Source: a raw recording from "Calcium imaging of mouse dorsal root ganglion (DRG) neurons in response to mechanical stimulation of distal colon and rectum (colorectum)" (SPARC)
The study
The authors image whole DRGs (T12 to S1) ex vivo, still connected to the colorectum, in warm Krebs solution. They apply distension, mucosal shear and chemicals to characterise colorectal afferents and locate them among the ganglia.

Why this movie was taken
It is one of many recordings across ganglia and stimuli. T13 ganglion, male, 26.4 weeks, zymosan group (not explained). From the file name, the stimulus is probably graded colorectal distension (15 to 60 mmHg); onset times are not recorded. 'Lyr1' is unexplained, perhaps a focal layer. VGLUT2 sensory neurons express GCaMP6f (brighter when calcium rises); only a small share of a ganglion's neurons serve the colon. Top: widefield fluorescence, reduced in size. Bottom: same field, aligned, showing each spot's rise over baseline relative to its surroundings (black none, white 5%), lightly smoothed; it hides field-wide changes, and focus shifts, movement or debris can light it up. Rings or crescents there when tissue shifts are probably dust. 175 frames, about 0 to 35 s (timing inferred), one in 12 kept, so brief events can be missed. Scale unknown.

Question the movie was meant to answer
Does calcium change in any neurons of this ganglion during the recording, and if so, which, when and for how long?

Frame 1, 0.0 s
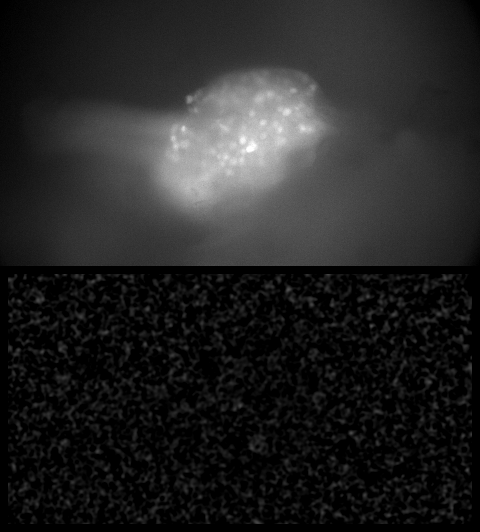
The T13 dorsal root ganglion holds the cell bodies of sensory neurons. Each sends one axon branch to peripheral tissue and another into the spinal cord, and only a small share serve the colorectum. When the gut wall is stretched, mechanically gated channels in the afferent endings depolarise the axon, and spikes travel toward the cord. Spikes that also invade the soma open voltage-gated calcium channels, and GCaMP6f, expressed here in VGLUT2 neurons, brightens within a fraction of a second and fades more slowly as calcium is cleared. The experiment probably asks which of these neurons respond to graded distension, and whether they fire briefly or throughout the stretch.

The ganglion now looks quiet. Its neurons form a packed oval, with a nerve or root trunk leaving one end and the other end tapering. Some somata, clustered in the middle and along the edges, outshine the diffuse glow of deeper cells, but steady brightness reflects expression, resting calcium and focus together, so it does not show that they are firing. The map of change holds only weak grain, equally strong outside the ganglion, and faint rings that are probably dust. No neuron stands above its baseline yet, though this cannot exclude activity already included in that baseline.

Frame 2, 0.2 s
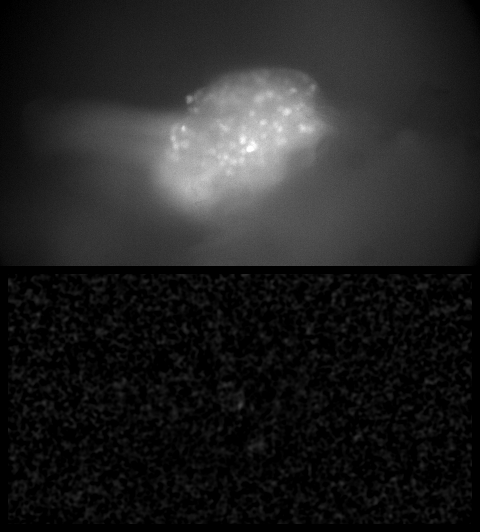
The ganglion's neurons remain quiet over this fifth of a second, with no soma showing a calcium rise that stands clear of the background. GCaMP6f can brighten within such an interval when a burst of spikes invades a soma, so a strong burst in a well-focused cell would probably have begun to show; a few spikes, or firing in deep, blurred cells, could still be missed.

The brightest new feature in the map is a faint, one-sided ring over the middle of the ganglion. It is several times wider than the individual somata there, and a second weak patch near the ganglion's lower margin was already present at the start. Both fit dust outlines exposed by a slight tissue shift better than a neuron filling with calcium. The same bright somata keep their relative brightness, so there is no sign yet of a response to distension.

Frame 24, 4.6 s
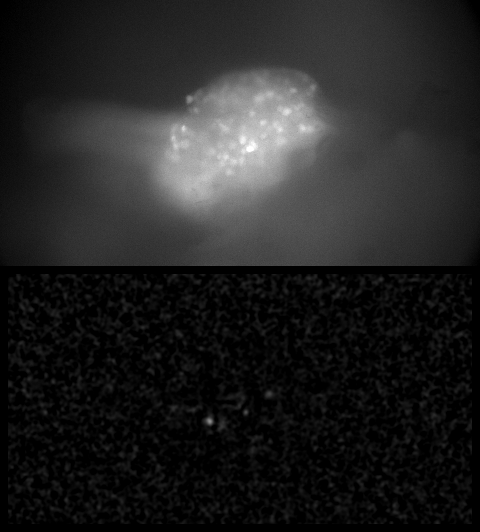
One neuron has probably begun firing: a compact, soma-sized calcium rise appears in the half of the ganglion nearer the large trunk, between the somata along that edge and the brightest central cell. It is faint at 1.6 s, strong by 2.4 s, peaks near 2.6 s at about 6% above rest, and then declines slowly while staying far above the grain at 4.6 s. A fast rise with slow relaxation suits a burst of spikes opening somatic calcium channels, with either continued slower firing or gradual calcium clearance keeping GCaMP6f bright. The small amplitude may reflect dilution by glow from out-of-focus cells.

A second neuron, toward the tapering end, has probably fired two short bursts: a weaker round spot rises at 2.4 s, fades by about 3.6 s and returns at 4.4 s in the same place. A smaller spot beside the brightest soma appears from about 4.4 s. Movement is the natural alternative next to so bright a cell, but the ganglion shifts by only a few hundredths of a soma's width here, so a small real calcium rise is likelier. Most neurons stay silent, as expected if few serve the colon, but without an onset time distension cannot be assigned as the cause.

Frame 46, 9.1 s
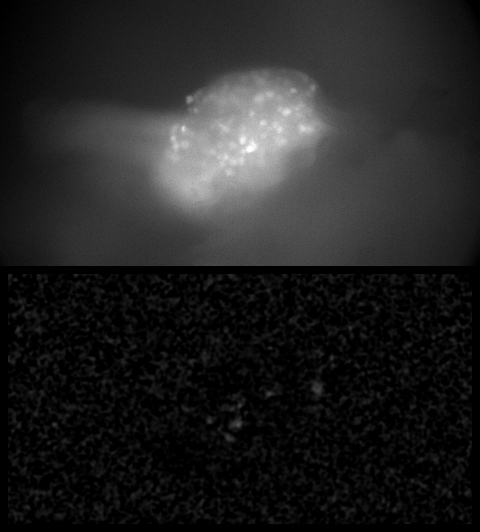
The first neuron's response is ending in a series of weakening bursts: its calcium signal dips near 5.2 and 6.5 s, recovers each time to about two-thirds of its peak, falls to about a third by 8.2 s and nears the grain at 9.1 s, some 8 s after it appeared. GCaMP6f in a DRG soma usually returns to baseline within 1 to 2 s (PMC6513768), so the cell probably fired repeatedly before slowing and letting pumps clear the calcium.

Neighbours in the central cluster have probably joined. A small spot farther from the large trunk is clear by 6.0 s and weakens by 9.1 s; a broader, blurred one between it and the brightest soma builds by 6.8 s and persists, perhaps from a deeper cell. The small soma beside the brightest cell gives a second, larger rise from about 6.4 s, which fades by 8.5 s.

The second neuron, toward the tapering end, falls silent near 6.5 s and then responds more strongly at about 8 s, at the same place, as repeated short bursts would. At the tapering end itself a soft patch grows from about 7.5 s and is clear at 9.1 s, either a late-responding neuron or edge movement. Staggered onsets could reflect different stretch thresholds, but without pressure timing that is a guess.

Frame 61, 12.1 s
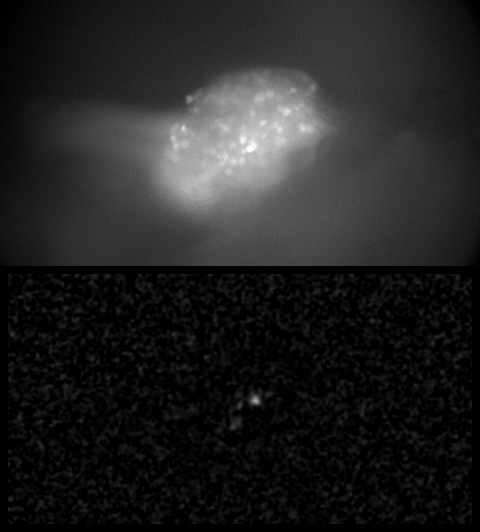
A new neuron in the central cluster has probably just fired a burst. Its soma-sized calcium rise sits just beside the brightest soma, on the side away from the blurred responder. It flickers faintly near 10.7 s, is barely raised at 11.1 s, then climbs steeply to be clear by 11.7 s and stronger at 12.1 s. That main onset, within about half a second, fits a few early spikes followed by a burst that loads calcium faster than the cell can clear it. Slight movement is less likely, since nearby bright somata show no matching change.

A weaker, soma-sized rise also appears near the ganglion's margin on the trunk side, growing from about 10.5 s, peaking near 11.5 s and fading by 12.1 s, probably a shorter or sparser burst in another neuron.

The cell at the tapering end has meanwhile finished its response. Its patch stays compact through 10.5 s, fades by 11.1 s and is gone by 11.9 s, about 4 s in all. That rise and decay at a fixed place, while the ganglion hardly moves, favour a neuron over edge movement, though its softness leaves doubt. The blurred cell remains weakly raised, while the first neuron stays nearly quiet. Activity thus passes between cells rather than rising together, perhaps through different thresholds or adaptation, or spontaneous firing.

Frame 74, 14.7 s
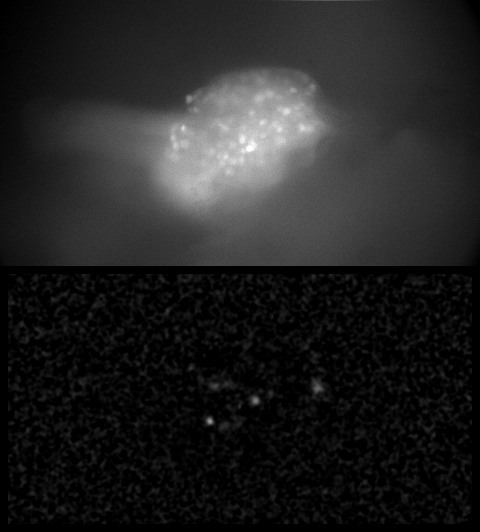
At least two neurons are now probably active together. The central cell that fired at about 12 s peaks near 12.5 to 13.3 s, then stays raised but weaker through 14.7 s. A single short burst would probably have faded further by now, so spiking has likely continued at a lower rate, keeping calcium entry close to the rate of clearance.

Toward the large trunk, a compact soma flickers weakly from 12.5 s, almost disappears at 13.9 s, then brightens sharply by 14.7 s, suggesting sparse spikes followed by a stronger burst. Its signal is centred exactly where the first responder's was, so this is almost certainly that neuron firing again. The second neuron, just beyond the central cell toward the tapering end, also gives a brief rise near 14.3 s.

The tapering-end patch returns at 13.3 s and holds from 13.9 s. This could be a second response, but the ganglion slides by about a twentieth of a soma's width over the same second and faint streaks appear elsewhere, so here tissue movement is harder to dismiss. The blurred central responder fades toward the grain. Recurrent firing could follow renewed stretch or be spontaneous.

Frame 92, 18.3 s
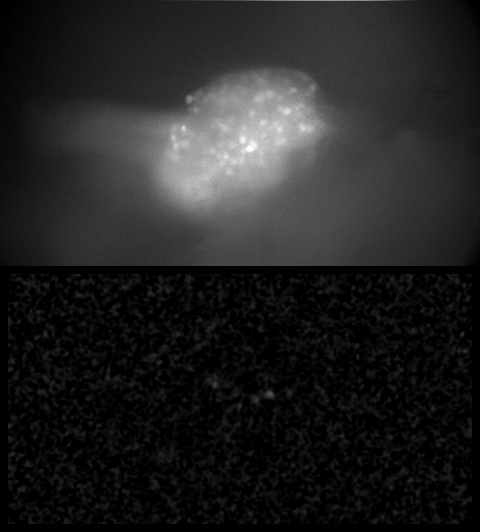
Two responses are ending while another neuron takes over in the central cluster. The trunk-side soma stays active through 16.5 s, weakens by 17.1 s and is near background by 17.7 s. The tapering-end patch peaks near 15.9 s, declines and is almost gone by 18.3 s. As spiking slows, pumps and exchangers presumably clear calcium faster than it enters. Their overlap could reflect shared drive from the gut, but the patch lasts about as long as a small displacement of the ganglion, so it remains the less certain response; the compact trunk-side cell does not follow that displacement.

The central cell drops sharply by 15.3 s and is lost in the grain by about 16 s, so its firing probably stopped. A compact neighbour on its tapering-end side is clear by 16.3 s and stays raised through 18.3 s. It lies exactly where the second neuron responded at 2 to 9 s, so that cell is firing again, in a longer bout than before. The central cell returns at 17.3 s and sinks again by 18.1 s, which suggests a brief further burst. Most neurons remain silent.

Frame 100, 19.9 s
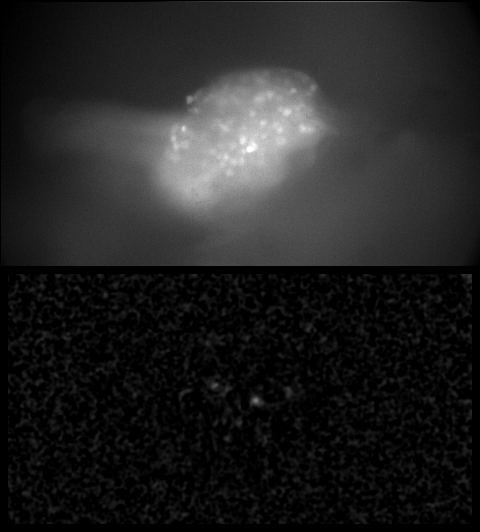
The central neuron has probably fired again, in two bouts: its calcium signal strengthens by 18.7 s, sinks through 19.5 s, then rises sharply to become the strongest in the ganglion at 19.9 s. A renewed burst would reopen its calcium channels before the last load was fully cleared. Its tapering-side neighbour fades from 18.5 s and is nearly at background by 19.5 s, so firing there has probably stopped.

On the trunk side of the brightest soma, a broad patch appears by 18.9 s, peaks near 19.1 s and is nearly gone by 19.9 s. It lies where the blurred, deeper responder was active from about 6 to 12 s, and may be that cell giving a shorter response. The first responder itself stays silent. What glows weakly between the central cell and the trunk-side margin is a separate, irregular patch that has hardly changed for several seconds, and looks more like a shifted edge than a soma firing. A spot nearer the tapering end emerges at about 18.5 s and then weakens slightly.

Crescents near the trunk-side edge and beside the central cell from 19.7 s accompany a sideways slip of the ganglion by less than a tenth of a soma's width, so the faint patches may be partly mechanical. The central cell's second rise comes too strongly, and from too compact a spot, for that.

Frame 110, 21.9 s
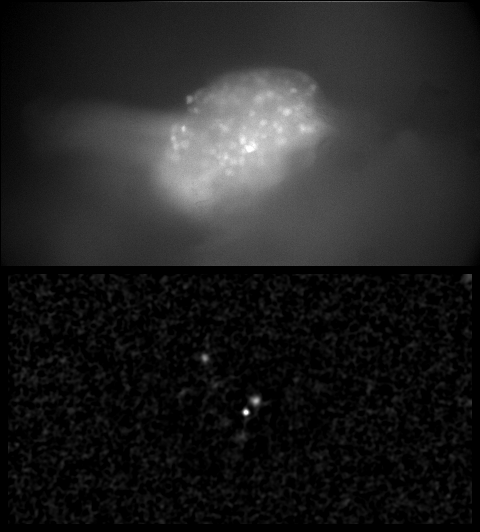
Two neurons that gave only weak responses earlier are probably recruited again, almost together, while the central cell keeps firing. Both are close to rest at 20.5 s and raised by 20.9 s. One, a small soma close against the brightest soma, climbs steadily to the strongest calcium signal so far by 21.9 s, about 9% above rest, so spikes are probably loading calcium faster than it is cleared. The other, near the ganglion's margin on the trunk side, rises less, pauses at about 21.3 to 21.7 s and then edges higher, so entry there outpaces clearance by less.

Their matched onset but different time courses, in compact, well-separated spots, argue for firing rather than a tissue shift, and the first cell's rise is much larger than the slight movement here could produce. A stronger stretch reaching both thresholds could explain the match, but so could coincidence.

The central cell stays raised throughout, favouring continued spiking over one burst. The weak, irregular patch between it and the trunk-side margin fades, as does the spot toward the tapering end. A faint patch beyond the central cluster is too new to judge.

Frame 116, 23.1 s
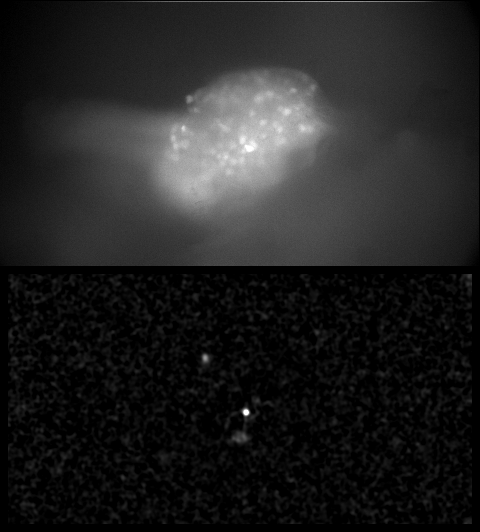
The central neuron has probably stopped firing while the two recently recruited cells carry on. Its calcium signal holds until about 22.1 s, weakens from 22.3 s and is nearly in the grain by 23.1 s. A fall within about a second suits GCaMP6f following calcium clearance once spikes cease.

The small soma beside it stays at the top of the map's range and its spot broadens slightly, so its calcium may still be climbing, probably driven by continued spiking. The neuron near the trunk-side margin holds a steady, lower level for over a second, as expected if slower firing balances clearance. Neighbours diverging like this fit separate afferents that adapt differently better than one shared input.

The faint patch beyond the central cluster is clear by 22.1 s and persists, widening a little. It could be one or more deep, blurred neurons, but its irregular outline and the faint arcs nearby leave tissue movement possible.

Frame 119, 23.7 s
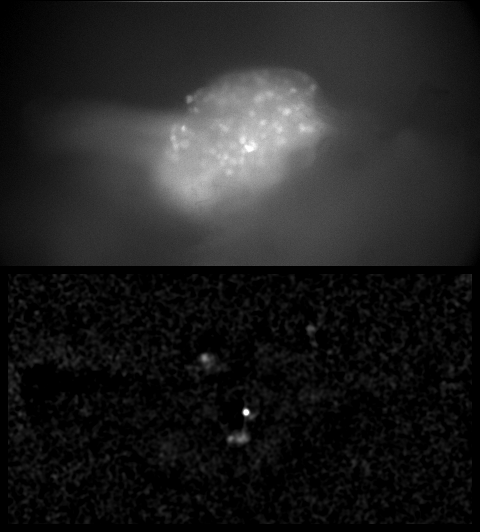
The small soma beside the brightest cell is probably still firing: its calcium signal stays compact and at the top of the map's range, and in the fluorescence itself its climb is levelling off at about 13% above rest, as if entry and clearance were coming into balance. The patch beyond the central cluster brightens and, by 23.5 to 23.7 s, resolves into two adjoining lobes. The lobe nearer the trunk sits on a discrete resting soma, where a small spot responded at about 5.5 to 9.5 s, and the other is broader and blurred, which fits two neighbouring neurons, one deeper, better than a single cell. A faint thread links the soma to this patch; it could be a calcium-filled process, but a movement edge is as likely.

The neuron near the trunk-side margin keeps its compact core, yet a soft halo spreads beside it at 23.7 s, perhaps from a deeper neighbour. A faint spot also appears near the tapering end's edge from 23.5 s. I would not count either as firing yet, because a broad dark band develops over the trunk at the same time: diffuse glow is being lost across the whole field, outside the ganglion as well as within it, and the map turns that uneven loss into bands and halos.

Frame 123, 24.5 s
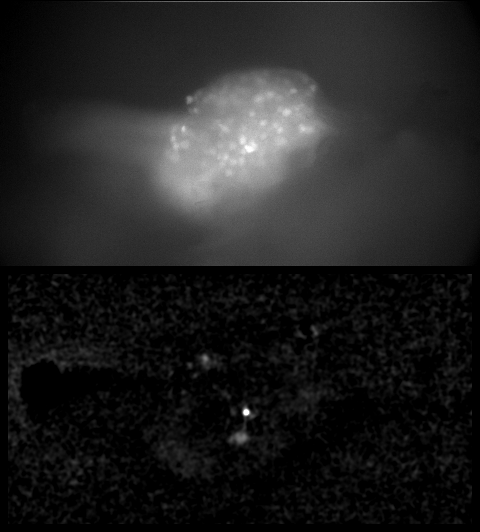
The small soma beside the brightest cell is probably still firing, now more than 3 s after its onset: its calcium signal stays compact and high while weaker signals around it change. Sustained spiking would explain this, as calcium keeps entering at least as fast as pumps remove it.

The neuron near the trunk-side margin is slightly weaker from about 24.1 s, perhaps as its firing slows. Its halo breaks into specks, so a deeper neighbour now looks unlikely. In the patch beyond the central cluster, the lobe nearer the trunk fades by 24.5 s while its partner holds. Separate sources would behave this way, so two neurons remain the better reading, although the ganglion jitters by about a twentieth of a soma's width from 24.3 s and could contribute. The spot near the tapering end's edge splits into crescents, as dust or a moving edge would.

The loss of diffuse glow deepens, to about a tenth over the trunk but only 3% over the ganglion, and the in-focus somata keep their sharpness and contrast. Focus has therefore not changed much; stray or out-of-focus light has probably fallen, for a reason nothing here records. The faint glow along the ganglion's lower, trunk-side margin is where that loss is smallest, and its lack of any soma-like outline means I would not call it firing.

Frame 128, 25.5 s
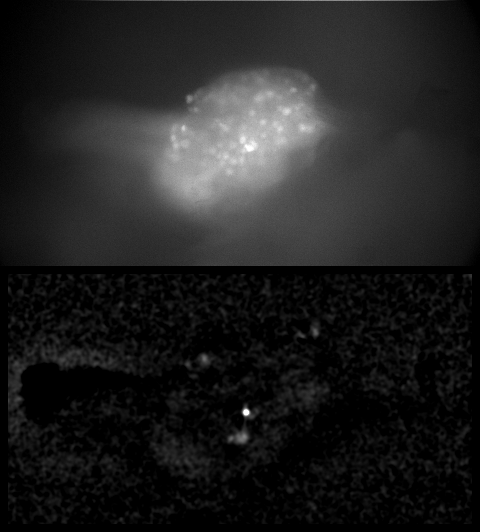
The small soma beside the brightest cell is probably still firing, more than 4 s after its onset. Its calcium signal stays compact and at the top of the map's range, and the underlying fluorescence shows no decline, so clearance has clearly not won. Some colorectal afferents fire throughout a stretch, but the slower adaptation is reported for pelvic muscular afferents rather than the splanchnic ones whose cell bodies lie at thoracolumbar levels such as T13 (PMC6288476). Without the pressure trace, calling this a slowly adapting afferent is a guess; ongoing spontaneous firing would look the same.

The patch beyond the central cluster shows two lobes again by 25.5 s, as the lobe nearer the trunk recovers. Two neighbouring neurons would explain this, but small jitter of the tissue could also split one blurred signal. The neuron near the trunk-side margin weakens further but is still well above the grain, so its response is not over.

The dark zone over the trunk persists, and a diffuse glow strengthens toward the tapering end without any soma-like outline. Together these reflect the continuing field-wide loss of diffuse light rather than wider recruitment. The crescents at the tapering edge fit a slightly moving edge.

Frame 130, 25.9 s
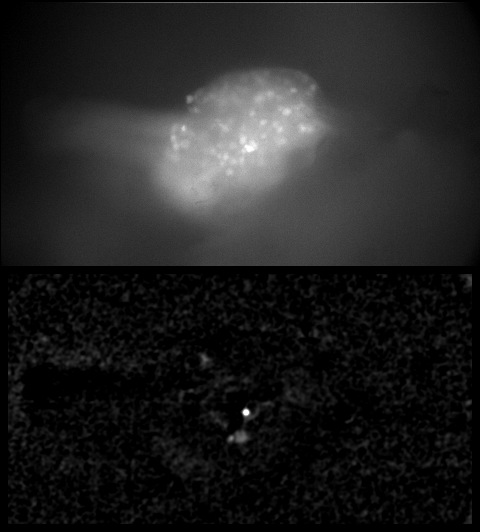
The diffuse glow lost from the field is now partly returning, which helps separate real firing from its effects on the map. By 25.9 s the dark zone over the trunk has shrunk and lightened, the soft marginal glows have faded, and the crescents near the tapering edge have nearly gone. Signals that fade as the glow returns were probably not calcium.

The small soma beside the brightest cell does not follow it: its calcium signal stays compact and at the top of the map's range, so sustained spiking remains the best explanation. The patch beyond the central cluster also persists, with its two lobes more distinct, which strengthens the case for two adjoining neurons holding raised calcium. Its thread to the soma has weakened, so it was more likely a movement edge than a process.

The neuron near the trunk-side margin weakens and loses its round outline. Its firing is probably slowing, as it has done since before the glow began to return, but new faint arcs nearby mean residual movement could contribute.

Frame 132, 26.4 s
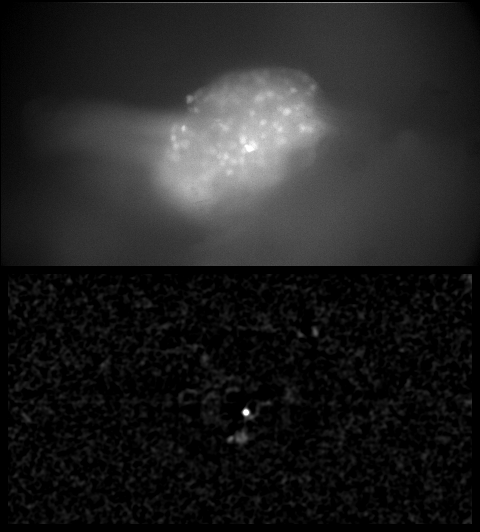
The small soma beside the brightest cell is probably still firing, now over 5 s after its onset. Its calcium signal remains compact and at the top of the map's range while the field's diffuse glow returns to within 1% of its earlier level: the dark zone over the trunk and the soft marginal glow are essentially gone by 26.4 s. A response unaffected by either the loss or the return of that light is hard to explain as an imaging effect.

The two-lobed patch beyond the central cluster also persists, but the broader lobe, farther from the trunk, dims by about a quarter while its partner holds, so one of its presumed neurons may be slowing and beginning to clear calcium. The neuron near the trunk-side margin falls to about 40% of its peak, still above the grain. It has been declining since about 25 s, so its response is probably ending rather than simply following the returning light.

Two small spots strengthen from 26.1 s on the ganglion's rim toward the tapering end. Their paired, elongated outlines suit a moving edge better than two recruited somata, and the arcs near the central cluster suggest that slight movement remains.

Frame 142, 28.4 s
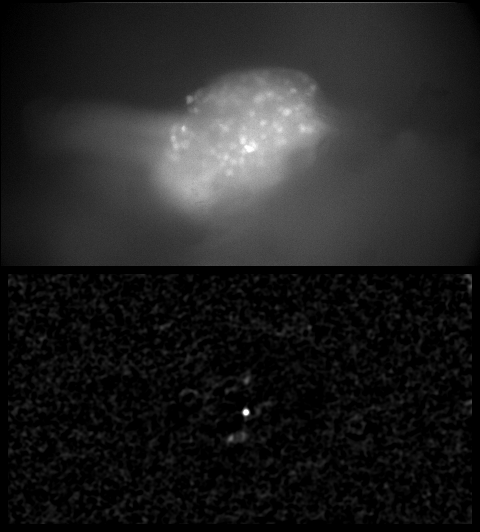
The small soma beside the brightest cell is probably still firing, more than 7 s after its onset. Its calcium signal stays compact and at the top of the map's range, and the fluorescence beneath holds near 12 to 13% above rest without any clear decline. GCaMP6f in DRG somata usually returns to baseline within 1 to 2 s (PMC6513768), so a cell that had fallen silent early should have dropped well below this. The steadiness fits continuing spikes, whether driven by stretch or spontaneous.

The two-lobed patch weakens, almost entirely in the lobe farther from the trunk, as if two neurons were slowing at different rates. A diffuse patch beside it at 26.8 to 27.0 s is gone by 27.8 s, either a short response in a deep cell or a brief imaging change. Across the central cluster, a faint spot becomes clear by 27.4 s, peaks at about 27.7 s and is weakening by 28.4 s, possibly a brief response in another neuron, though nearby arcs leave movement possible.

The trunk-side margin neuron sinks to the grain at about 27.8 s, some 7 s after its onset, so its response has ended. The paired rim spots vanished by 26.8 s, which suits a moving edge.

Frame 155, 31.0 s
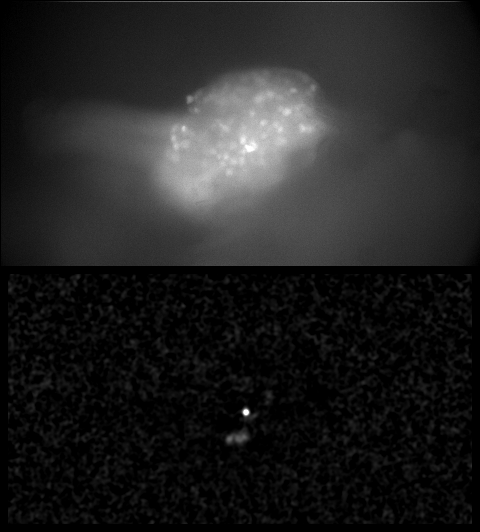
The small soma beside the brightest cell has probably kept firing for about 10 s. Its calcium signal stays compact and at the top of the map's range, and the fluorescence beneath remains flat, so clearance has not caught up. So steady a plateau suggests a balance of entry and clearance in a tonically active neuron, although an indicator close to its own ceiling could hide changes in spike rate.

In the two-lobed patch, the lobe farther from the trunk recovers. It is dim until 29.2 s, brighter by 29.8 s and then level with or above its partner, so the slowing I described was temporary. Renewed spiking in one of two adjacent neurons would explain why the lobes change separately. The arcs nearby persist through 30.2 s and are gone by 31.0 s while the patch stays bright, which argues against a shared movement cause.

The faint spot across the central cluster fades through about 30 s, so sustained recruitment there now looks unlikely. A weak patch toward the tapering end at 31.0 s lies where the second neuron fired earlier. It may be that cell starting again, but it is too new to be sure.

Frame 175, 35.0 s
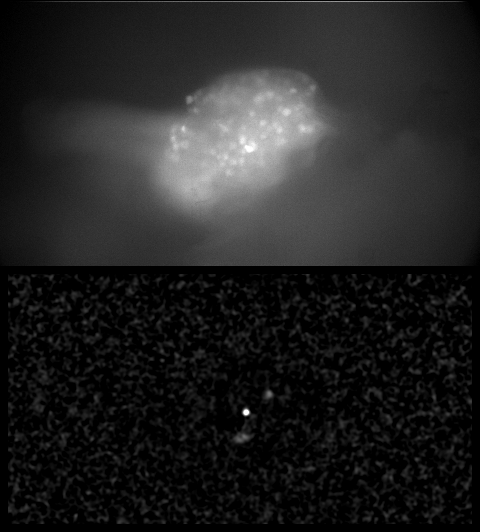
The small soma beside the brightest cell is probably still firing when the recording ends, about 14 s after its onset. Its calcium signal remains compact and at the top of the map's range, and the fluorescence beneath is as high as it was 8 s earlier, so the response has no visible offset. Sustained spiking remains the likeliest cause. A damaged cell that clears calcium poorly could look similar, but this soma cleared its two small rises in the first 9 s, so its pumps were working then.

In the two-lobed patch, the lobe nearer the trunk weakens through 33.0 s and is nearly lost by 33.6 s, while its partner dims but persists. Two neighbouring neurons slowing at different times would explain this, though focus drift in deep cells is not excluded.

The patch toward the tapering end is soma-sized by about 32 s, dips near 33.6 s, then strengthens by 34.4 s and holds. It is centred within a soma's width of the second neuron, seen at 2 to 9 s and again at 16 to 19 s, so that cell has probably begun another bout, sparse at first and then stronger. The margin neuron shows only a faint flicker near 33.6 s. Most neurons stay silent.

